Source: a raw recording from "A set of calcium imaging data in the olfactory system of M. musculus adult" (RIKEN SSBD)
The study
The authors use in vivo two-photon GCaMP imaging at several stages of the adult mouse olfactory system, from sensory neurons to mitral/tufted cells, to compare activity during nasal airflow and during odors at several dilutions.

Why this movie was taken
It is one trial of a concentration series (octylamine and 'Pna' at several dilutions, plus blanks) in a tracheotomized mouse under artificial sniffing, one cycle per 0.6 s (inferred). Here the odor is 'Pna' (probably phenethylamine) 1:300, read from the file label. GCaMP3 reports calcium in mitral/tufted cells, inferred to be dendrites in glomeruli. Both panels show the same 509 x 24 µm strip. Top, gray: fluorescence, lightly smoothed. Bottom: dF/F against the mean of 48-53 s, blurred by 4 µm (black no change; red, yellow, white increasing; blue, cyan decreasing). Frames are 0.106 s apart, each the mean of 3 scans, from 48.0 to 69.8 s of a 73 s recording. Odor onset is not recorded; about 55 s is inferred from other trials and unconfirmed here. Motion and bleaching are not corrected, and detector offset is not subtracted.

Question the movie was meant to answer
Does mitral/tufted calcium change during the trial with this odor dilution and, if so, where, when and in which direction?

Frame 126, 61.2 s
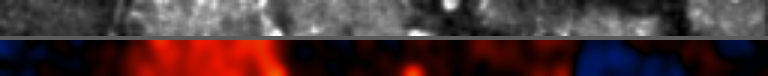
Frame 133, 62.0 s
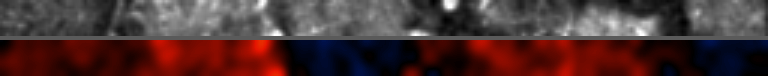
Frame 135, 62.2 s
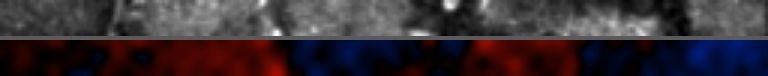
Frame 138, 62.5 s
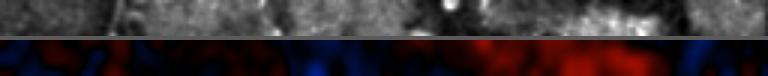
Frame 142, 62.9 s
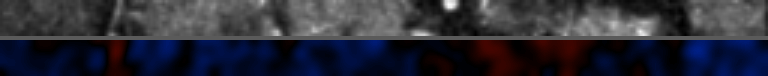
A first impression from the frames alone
Largest burst of the trial follows the presumed odor offset and decays over successive sniff cycles. Seen: the patch jumps across its whole width at 61.2 s, peaks near 50% at 61.4-61.5 s in the expected part of the cycle, is still strongly raised at 61.7 s, and then shows only a 16% shoulder at 62.0 s and about 4% at 62.6 s. Each later cycle is thus about a third to a quarter of the one before. The notes report no such burst in the blank and a smaller one after weak octylamine. Inference: it could be release from odor-evoked inhibition of an airflow-switch response, rebound firing, or a true sensory off-response. The stepwise decay suggests a resource or drive that is used up per sniff.

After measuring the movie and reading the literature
Glomerulus flares for one sniff at odor's end
In all four odor trials from one mouse, one spot in the smell center rises for a single sniff just as the odor appears to end (clearly in three), perhaps because the odor had been masking a response that this spot also gives to a 'no-odor' blank, although the cause was not tested.

The glomerulus beside the dim one (G2) responds modestly to Pna. Then, at 61.2 s, it flares to 96% on the expected sniff. Its mean over that sniff is 77%, against 18% over the five before. The flare fills G2 and stops at its edge. It is the largest G2 event in the 22 s shown; the rest of the 73 s is unseen. Motion, clipping and duplicate frames do not explain it, nor does averaging, which treats all regions alike. The observation stands.

The rise recurs on the matching sniff in 4 of 4 odor trials, clearly in 3, weakly after octylamine 1:100. The one blank has none. But the blank is not silent: there G2 gives its strongest sustained response, from 56.1 to 62.5 s. More octylamine means less G2 activity. In 4 of 4 odor trials G2 is low on the first sniff on which other glomeruli respond. So odor probably suppresses something G2 would otherwise do.

Cause is untested, as there are no valve times, repeated blanks, varied durations or sensory-terminal images. I favor lifted masking at about 50%: the odor clears just before the blank-type drive does, leaving G2 briefly free. This is the reader's first idea, with the blank as its new support.

Several measurements weigh against it. The blank's window predicts two raised sniffs after the odor; 3 of 3 octylamine trials show one. The Pna burst exceeds even the blank's first sniff, so rebound or protection from adaptation may add. The spatial match to the blank (r 0.90) is little better than to ordinary sniffs (0.79) and shows only that the same glomerulus is active. A late start of the single blank cannot be excluded, and would remove the timing argument. Rebound, washout through a low concentration, a valve transient and a true OFF response therefore stay open. Simple rebound fits poorly, because the most suppressed trial bursts least.

The reader's stepwise depletion is weakly founded. It rests on two intervals, one containing calcium tail. In the blank, G2 peaks fall 9-13% per sniff at first, or 24% on the first step after deconvolution, not 65-75%.

Offset responses in glomeruli are in print; PMC3578271 is nearest. Decrement-sensitive mitral/tufted cells, clearance transients and mixture suppression are too. What remains is one glomerulus, in one mouse, that combines a blank response, suppression by odor and a one-sniff flare. The probable source paper could not be read and may show it. The useful lesson is that an off response should be read beside its blank.

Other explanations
1. Post-inhibitory rebound of mitral/tufted cells, about 15% alone. For: one-sniff form; burst larger than the blank's first sniff; G5 overshoots after deep suppression (1:100: -32 -> 28, 37, 34%). Against: in G2, 1:100 is most suppressed and bursts least, while Pna stays raised and bursts most.

2. Odor washing out through a low concentration that excites G2, or a contaminated blank line, about 15%. For: a single sniff fits a passing concentration; G5 is excited by 1:2700 and suppressed by 1:100. Against: G2 dips rather than rises as odor arrives, 4 of 4; but arrival may be too abrupt to show it.

3. Pressure or flow transient at valve closing, about 10%. For: one sniff only, fixed time. Against: none in the blank at 61.2 or 62.5 s (1 blank); varies from 96% to a weak blip.

4. True sensory OFF response, about 8%. Same timing; cannot be excluded without terminal imaging.

5. Resource used up per sniff, as a reason for the decay: disfavored. In the blank, G2 peaks fall 9-13% per sniff at first (74, 67, 58, 53, 46), though deconvolved input falls 24% on the first step. The Pna fall is 65-80%. A bigger burst could deplete more, so this is not a strict refutation.

6. Motion, clipping or splicing: about 1%.

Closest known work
Nearest: PMC3578271 (passages read): OFF responses in juxtaglomerular neurons (3% of responding cells) and 2% of responding glomerular regions, latency following odor duration. Same: calcium rise at odor offset in glomeruli. Differs: mainly juxtaglomerular cells, synthetic dyes, duration varied. Left as new: a single-sniff offset burst in a glomerulus that also responds to the blank and is suppressed by odor.

PMC6397952 (passages read): mitral/tufted cells signal sniff-to-sniff concentration decrements. Same: response to a drop. Differs: awake mice, spike counts; no shared blank response in passages read.

PMC6597857 (passages read): artificial inhalation; small transients just after odor attributed to incomplete clearance; clean-air responses in 9.5% of superficial tufted cells. Same: preparation type and post-odor transients. Differs: described as small.

PMC7335155 (passages read): mixture suppression in olfactory sensory neurons. Same: possible masking mechanism. Differs: deliberate mixtures; no offset unmasking in passages read.

PMC8127944 (passages read): counts 1 s after a plume as response because of rebound in tufted cells. PMC8059884 (passages read): slow return after offset; no burst in passages read.

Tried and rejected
- Motion, duplicates, clipping: rejected.
- Off-rhythm burst or lucky frame sampling: rejected by phase and sniff means.
- Burst size following G2 suppression: not seen; 1:100 and Pna are in the opposite order.
- Spatial match to the blank as proof of the same drive: withdrawn; ordinary sniff maps match almost as well.
- Clock-shift test for the blank: inconclusive.
- Two-sniff prediction from the blank window: failed in 3 of 3 octylamine trials.
- Threshold onset detection: did not give offset times.
- Source paper and valve or blank artefacts in print: searches 12, 17, 23, 30 found nothing describing this.

